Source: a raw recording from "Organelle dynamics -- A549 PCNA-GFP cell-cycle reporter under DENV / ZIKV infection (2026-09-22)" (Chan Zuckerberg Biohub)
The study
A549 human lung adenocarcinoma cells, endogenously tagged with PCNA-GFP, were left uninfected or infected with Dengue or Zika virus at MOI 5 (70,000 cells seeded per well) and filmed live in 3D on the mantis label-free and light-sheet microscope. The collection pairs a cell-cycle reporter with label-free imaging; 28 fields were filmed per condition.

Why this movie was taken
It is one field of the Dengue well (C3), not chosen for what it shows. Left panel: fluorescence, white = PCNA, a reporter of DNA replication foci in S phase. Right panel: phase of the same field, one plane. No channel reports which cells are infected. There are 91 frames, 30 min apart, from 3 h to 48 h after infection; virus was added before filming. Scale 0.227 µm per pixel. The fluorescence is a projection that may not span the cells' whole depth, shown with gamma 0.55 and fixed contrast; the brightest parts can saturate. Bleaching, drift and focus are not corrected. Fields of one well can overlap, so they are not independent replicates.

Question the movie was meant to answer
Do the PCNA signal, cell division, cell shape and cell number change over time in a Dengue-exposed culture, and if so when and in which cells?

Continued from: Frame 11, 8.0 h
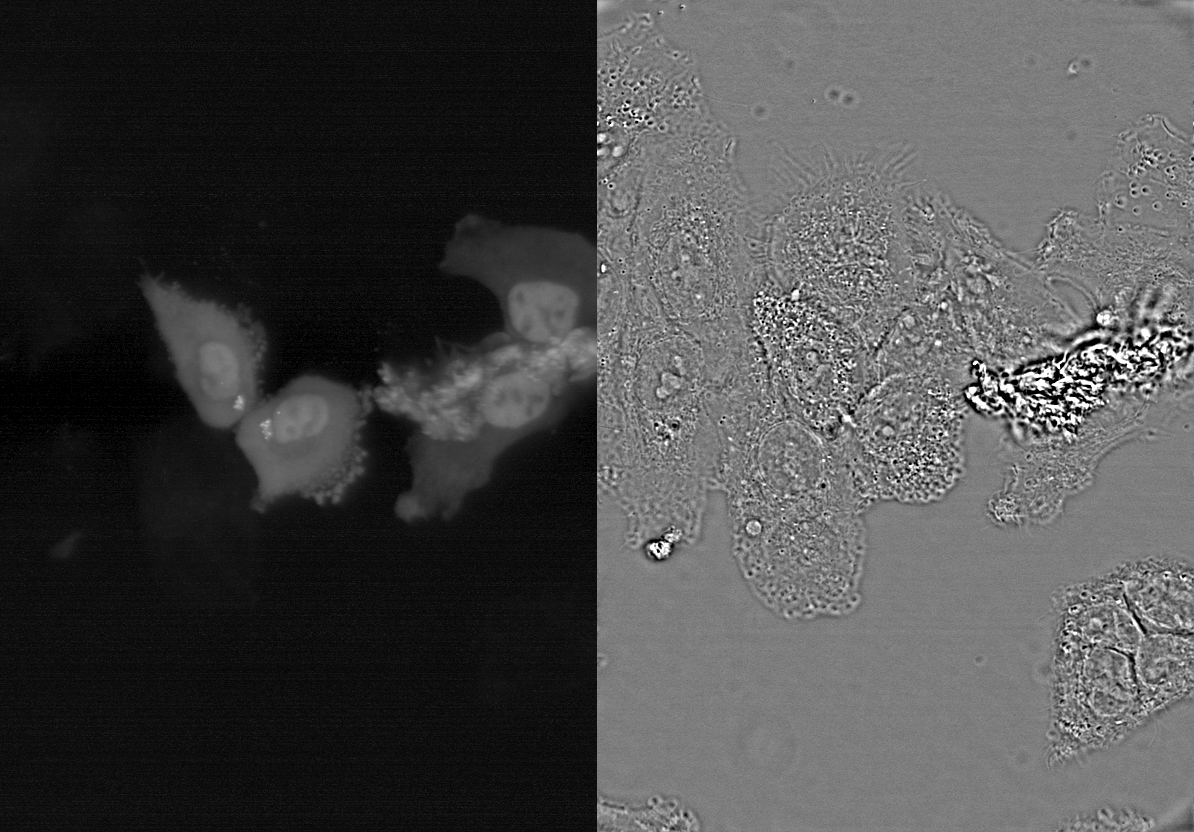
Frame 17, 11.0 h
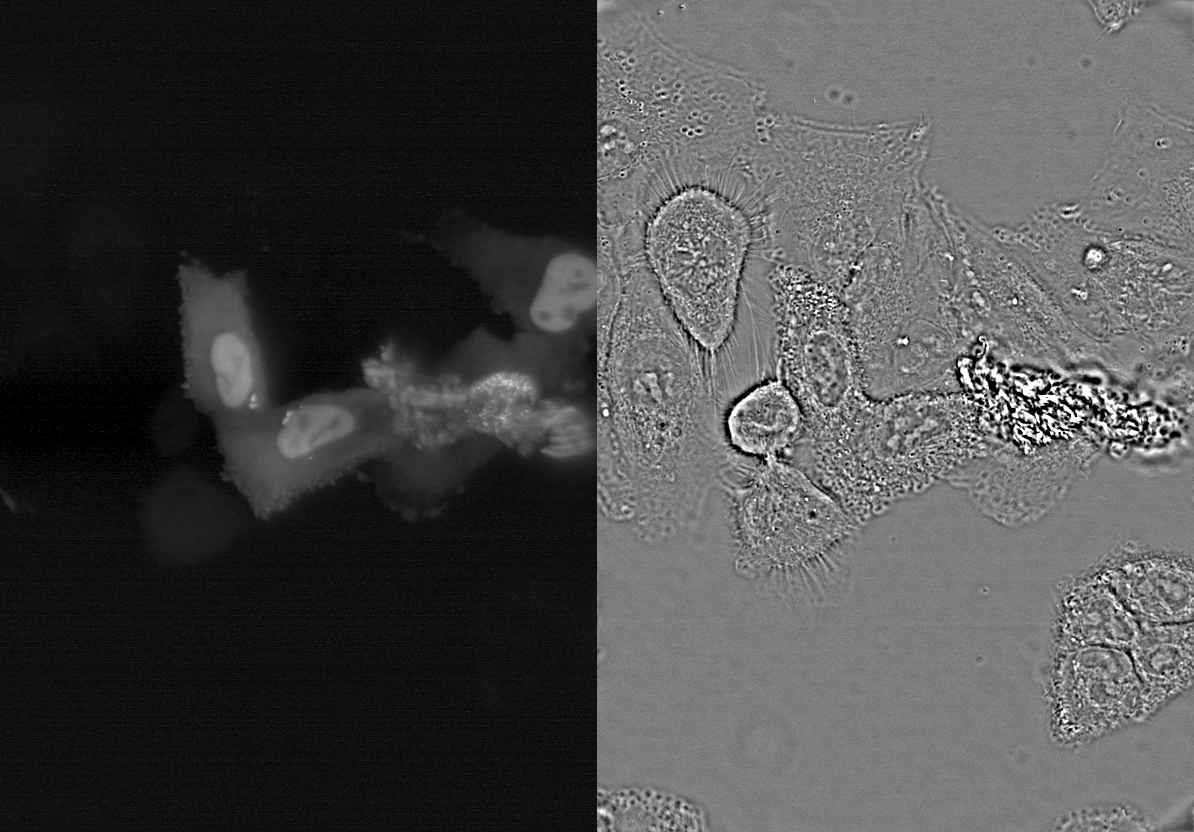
One daughter of the second division commits to a new round of DNA replication. Fine PCNA foci first show in the nucleus beside the clump at 10.5 h and fill it brightly by 11 h, as expected when clamps load at early-S origins. Born around 6 to 6.5 h, it spent only about four hours in G1, so exposure did not impose a long G1 arrest here. Its sister still has smooth PCNA, so the two differ in timing. The first pair's nuclei also stay smooth, consistent with G1, while their inherited puncta persist outside them.

Weakly labelled cells are cycling too. Below the first pair, one narrows at 10.5 h and by 11 h forms two bodies joined by a thin neck, probably cytokinesis. Another rounds up to their upper left, with retraction fibres and no clear nuclear outline, probably prometaphase. The unlabelled cell that contracted at 8 h blebs vigorously as two lobes at 8.5 h, then respreads by 9 h, suggesting division, though its daughters are not clearly resolved.

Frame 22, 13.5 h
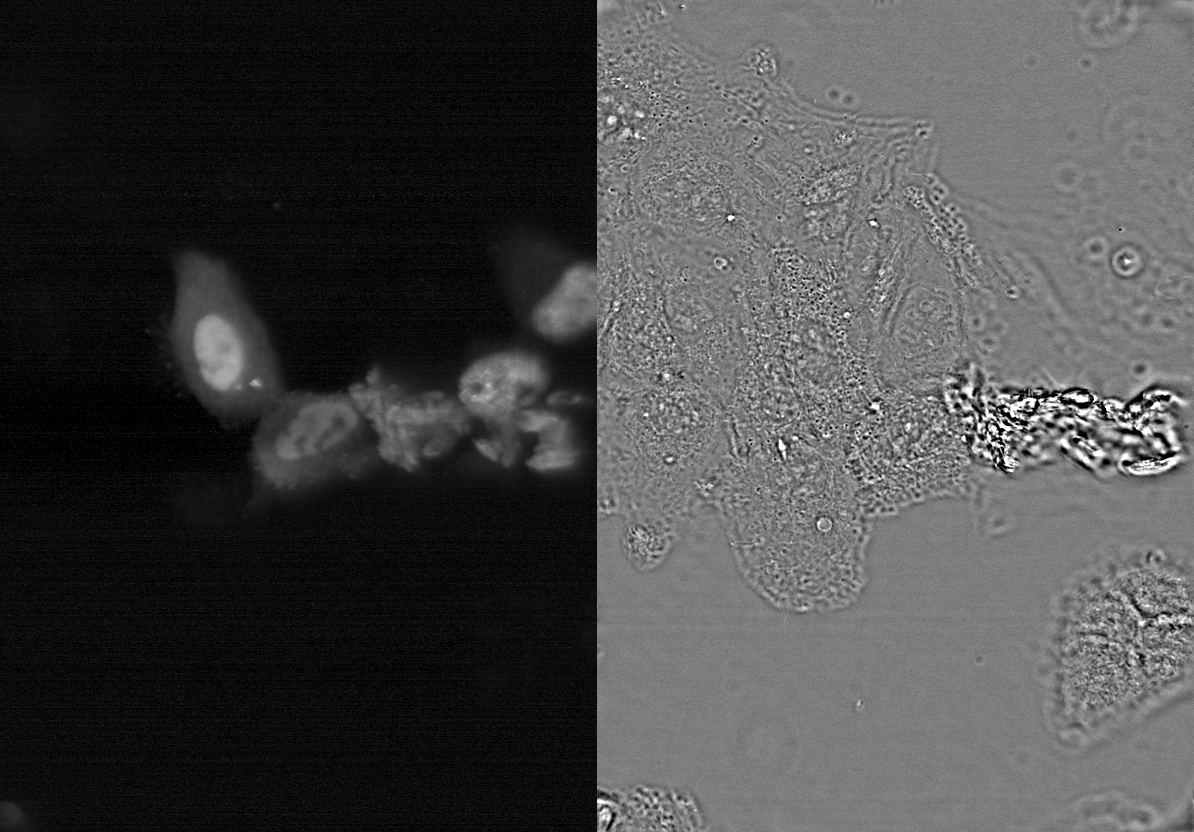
The daughter beside the clump continues replicating its DNA, about 3 h after its first foci. PCNA foci become denser and brighter through 13 h, filling the nucleus except for the dark nucleoli. That fits many active forks in early to mid S, without the few large foci of late S. Its nucleus also moves out from the clump toward its sister. The sister stays smooth until 13 h; its mottling at 13.5 h could be the start of S, but softer focus makes that uncertain.

In the first pair, both nuclei still lack replication foci, fitting continued G1. The upper one keeps bright puncta outside its nucleus, while the lower one's puncta fade.

The weakly labelled culture keeps dividing. The prometaphase-like cell splits into two blebbing bodies by 11.5 h and respreads by 12 h. Its lower-left neighbour rounds by 12.5 h, becomes two blebbing bodies by 13 h and flattens by 13.5 h. Exposure therefore causes no evident mitotic arrest in these cells, though their infection status is unknown.

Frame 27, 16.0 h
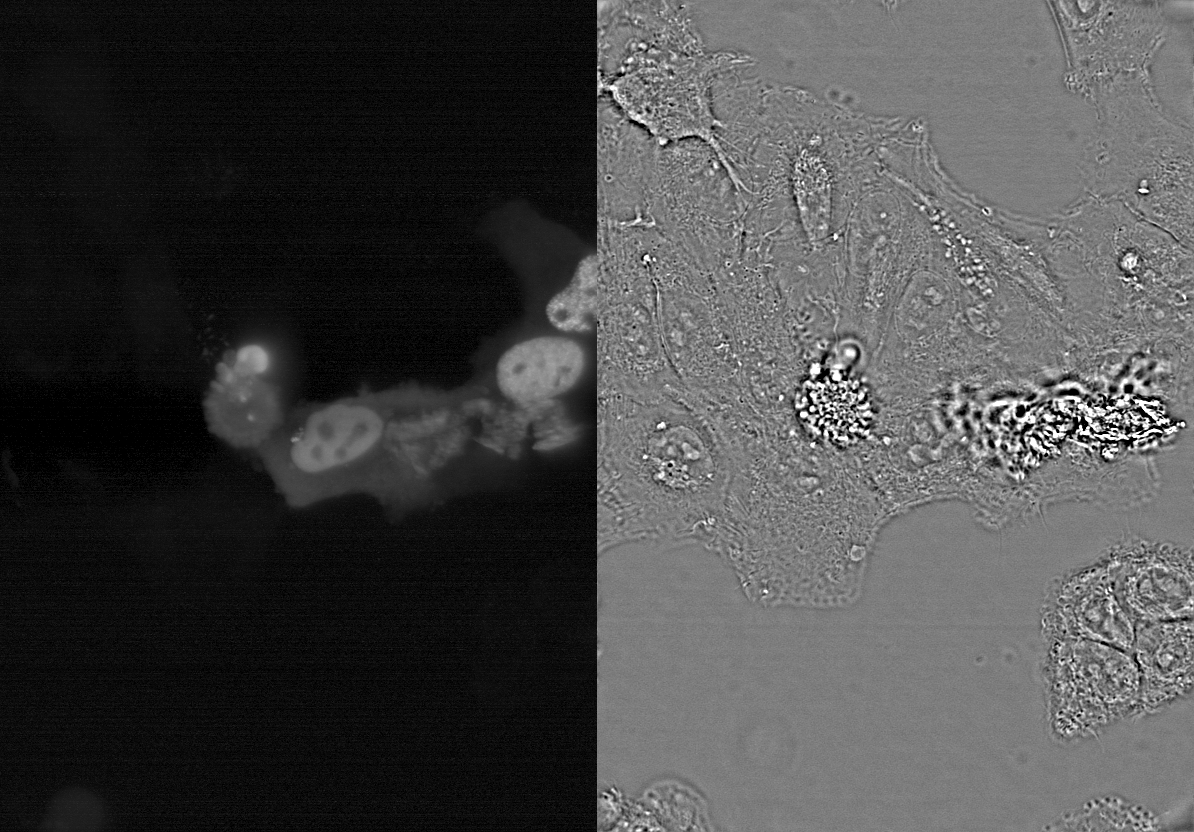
The upper daughter of the first pair dies between 15.5 and 16 h, probably by apoptosis. It was spread with an intact, focus-free nucleus, then shrinks into a blebbed, highly refractile body; PCNA loses its nuclear outline and concentrates in a compact blob, with small fragments strewn over the vacated ground. Mitosis is unlikely: the cell had shown no S phase and is fragmenting. It still carried bright puncta until 15.5 h, so damage from the faulty previous mitosis is as plausible as Dengue. Its sister survives, with smooth PCNA, weak puncta and a broader cell body, still fitting G1.

In the second pair, both nuclei hold strong foci at 14 h, confirming that the sister is also in S, about 3.5 h behind. The two nuclei stay apart and can be followed without a gap. The early replicator, next to the clump, loses its foci between 14.5 and 16 h and becomes nearly even, so its S phase lasted only about five hours; no stage of few large foci was caught, though soft focus at 15 h could hide one. The later replicator still holds coarse foci at 16 h.

The unlabelled cell at the upper left contracts, leaving thick fibres; its fate is unclear.

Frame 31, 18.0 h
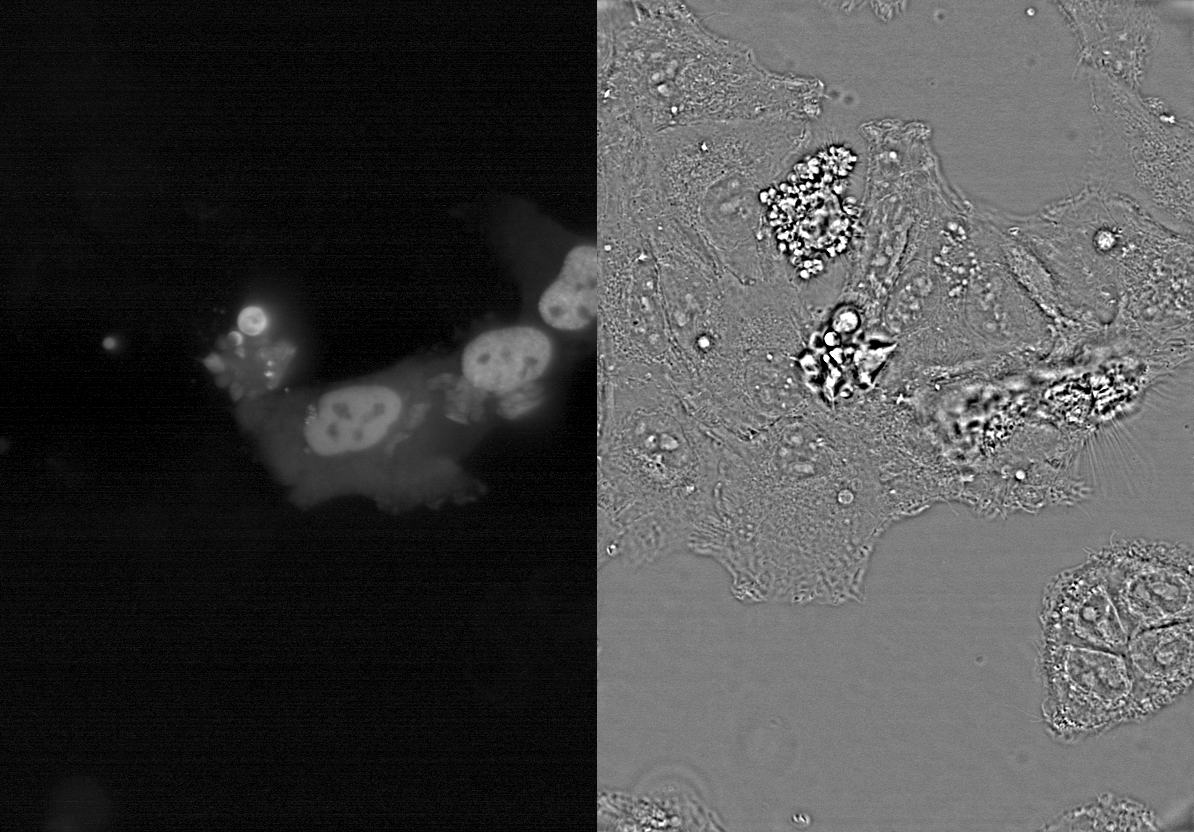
The dead daughter of the first division breaks up, supporting apoptosis over mitosis: its blebbed body becomes angular fragments by 17 h, and PCNA stays concentrated in a shrinking, spherical body. A PCNA-positive fragment appears over a neighbouring cell at 17 h and shifts farther away; it may have been engulfed, though drift is possible. A second, unlabelled cell above it probably dies too, becoming a cluster of refractile blebs by 17.5 h that has not respread by 18 h. Dengue-induced death is possible but unproven.

The surviving sister spreads along its free edge, yet its nucleus remains focus-free about 11.5 h after birth. This long G1 could reflect a p53 response to its faulty mitosis, as A549 cells retain p53.

In the second pair, the outer nucleus loses its foci between 17 and 18 h, about four hours after they appeared, so its S phase is ending. Its sister, next to the clump, stays as even as the focus-free survivor, so it has probably been in G2 since about 16 h. The cell edge beside the clump retracts, leaving fibres. The contracted upper-left cell is flat again by 16.5 h, so it survived.

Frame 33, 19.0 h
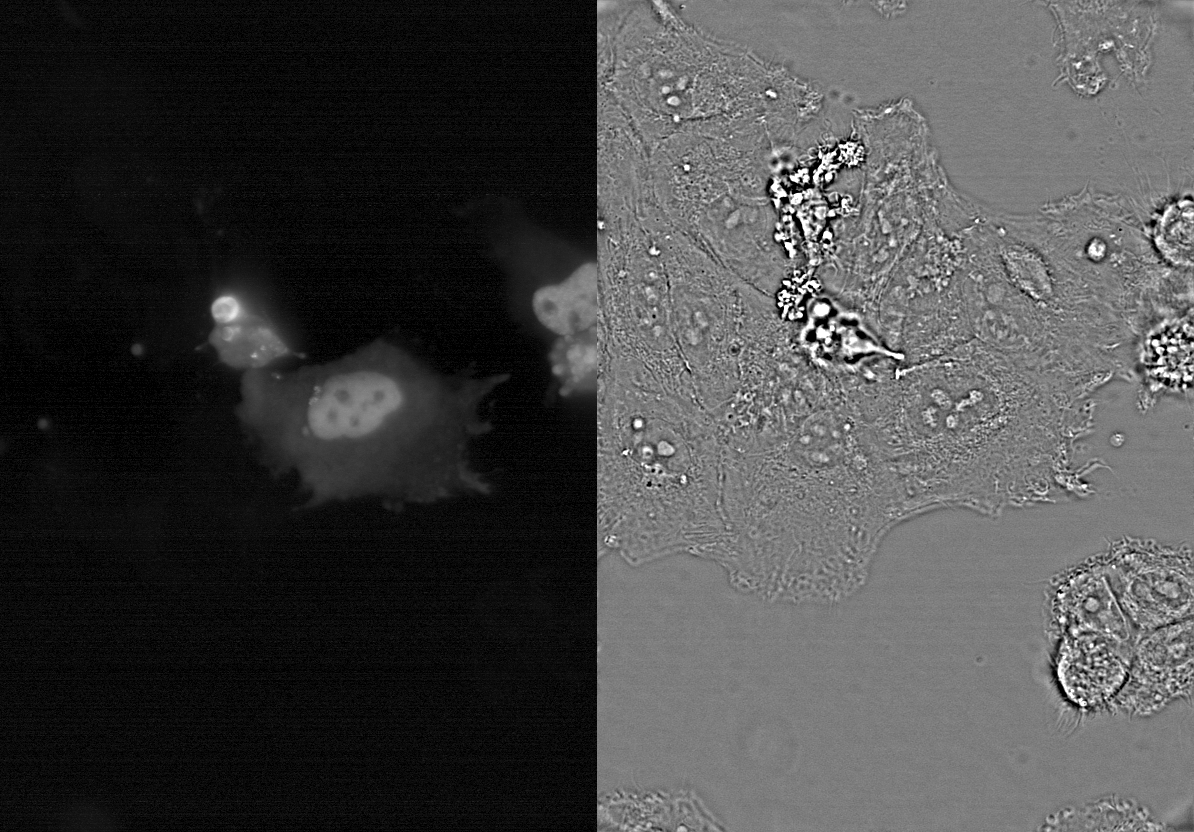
The daughter beside the clump collapses abruptly, probably by apoptosis and about 2.5 to 3 h after its replication foci faded. At 18 h its nucleus is intact and even; by 18.5 h its body has retracted against its sister into a mass of blebs with no nuclear outline, and at 19 h PCNA lies in uneven lumps. Mitosis fits less well, since PCNA should fill the cell evenly. As the cell contracts, the clump it carried swings up out of focus at 18.5 h and has left its former place by 19 h, uncovering the body, much as it lifted when the mother cell rounded. Its first mitosis looked ordinary, so the faulty-mitosis explanation would not apply here; Dengue or harm from the clump are possible. The sister's nucleus persists without foci.

The unlabelled blebbed cell fragments without respreading, strengthening the case for death. The first pair's survivor spreads, but its PCNA stays smooth, with puncta beside the nucleus, prolonging its apparent G1.

Other cells may still be cycling: one in the lower four-cell island rounds by 19 h with retraction fibres, as does an unlabelled cell at the field's edge, both probably entering mitosis.

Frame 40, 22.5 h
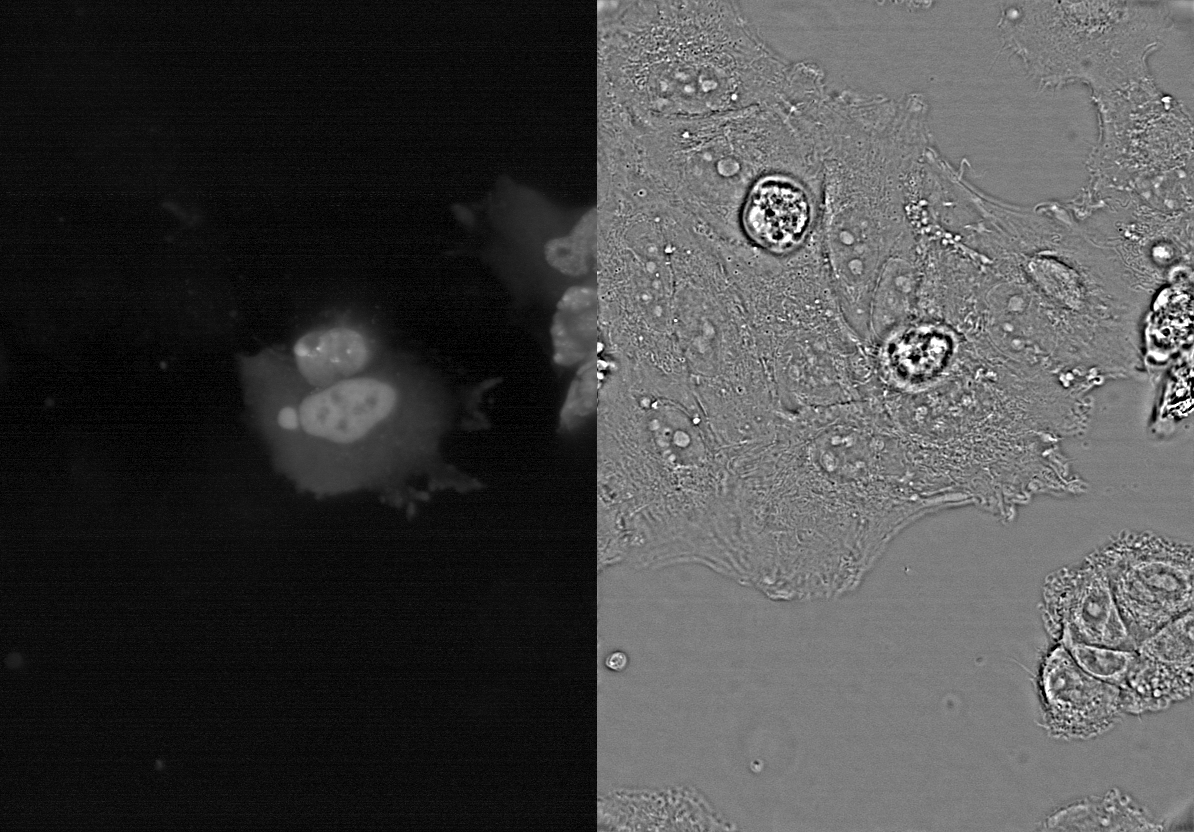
The second pair's remaining sister loses PCNA from its nucleus after its S phase. Between 19.5 and 21 h its nuclear signal falls by about half while its cytoplasm brightens by more than half, and the nucleus turns finely granular without coarse foci. The first pair's survivor keeps its level, so bleaching does not explain this. A leakier nuclear envelope, PCNA export or a thinner nucleus could; the outline persists, so this is not mitosis. Its collapsed sister rounds into a sphere with bright PCNA lumps, supporting death.

Dead cells are being compacted, probably as neighbours engulf them. The unlabelled dead cell's blebs draw into one tapered body by 19.5 h, then a sphere by 21 h. The first pair's dead daughter does the same more slowly: its bright PCNA ball merges into a rounder remnant by 22.5 h, now against its surviving sister's nucleus, either taken up or merely lying on top.

Beside the survivor's nucleus, a PCNA-positive speck grows from about 20 h into a smooth body roughly as bright as the nucleus. An inherited micronucleus importing PCNA fits best, though a nuclear bleb or swallowed fragment is possible. The main nucleus still lacks foci about 16 h after birth.

The lower island's rounded cell divides by 19.5 h and its daughters respread, while a cell at the left edge begins to bleb at 22 h, so division and death coexist.

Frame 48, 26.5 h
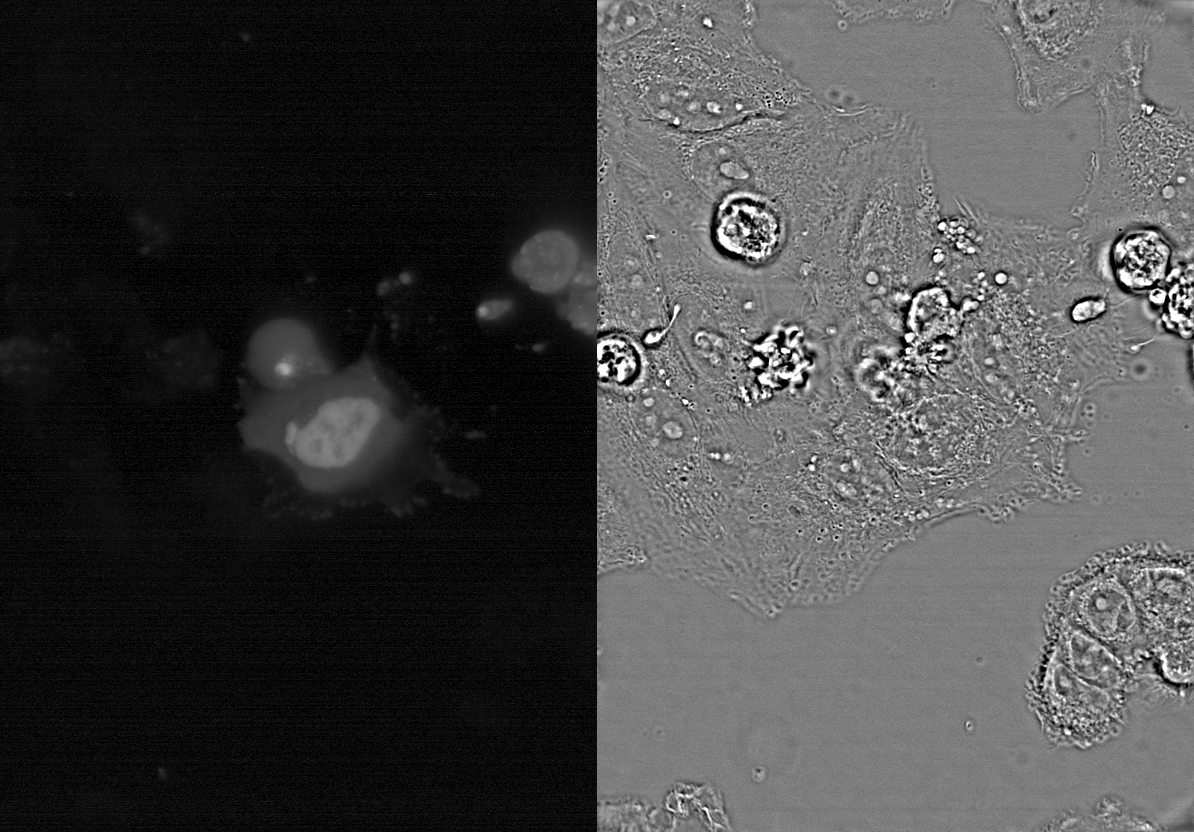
Cell loss spreads to cells that had looked healthy. An unlabelled cell collapses into refractile blebs by 23 h and does not respread, so it is probably dying. The left-edge cell that was already blebbing at 22 h draws out thick, branched strands by 24 h and is a granular sphere by 25.5 h; blebs before rounding favour death over mitosis. A granule-filled flat cell beside the first pair's dead daughter collapses at 25.5 h. In the second pair, the remaining sister, whose nucleus had lost much of its PCNA, withdraws its lamella at 24.5 h, becomes irregular, and is a sphere filled with PCNA by 26.5 h. A prolonged, ragged collapse favours death, but late mitotic entry remains possible. Virus-induced death is plausible on this timescale, as are accumulated stress and light damage.

The first pair's dead daughter is a PCNA-positive sphere with one bright spot. At 26 h it lies at the survivor's outer margin, which argues against uptake; by 26.5 h it softens and loses refractility, perhaps as its membrane fails.

The survivor's nucleus still lacks foci 20 h after birth, supporting prolonged G1 or arrest. The small PCNA body flattens against it, so a micronucleus or nuclear bleb both remain possible. In the lower island, a second cell rounds with retraction fibres at 26.5 h, probably entering mitosis.

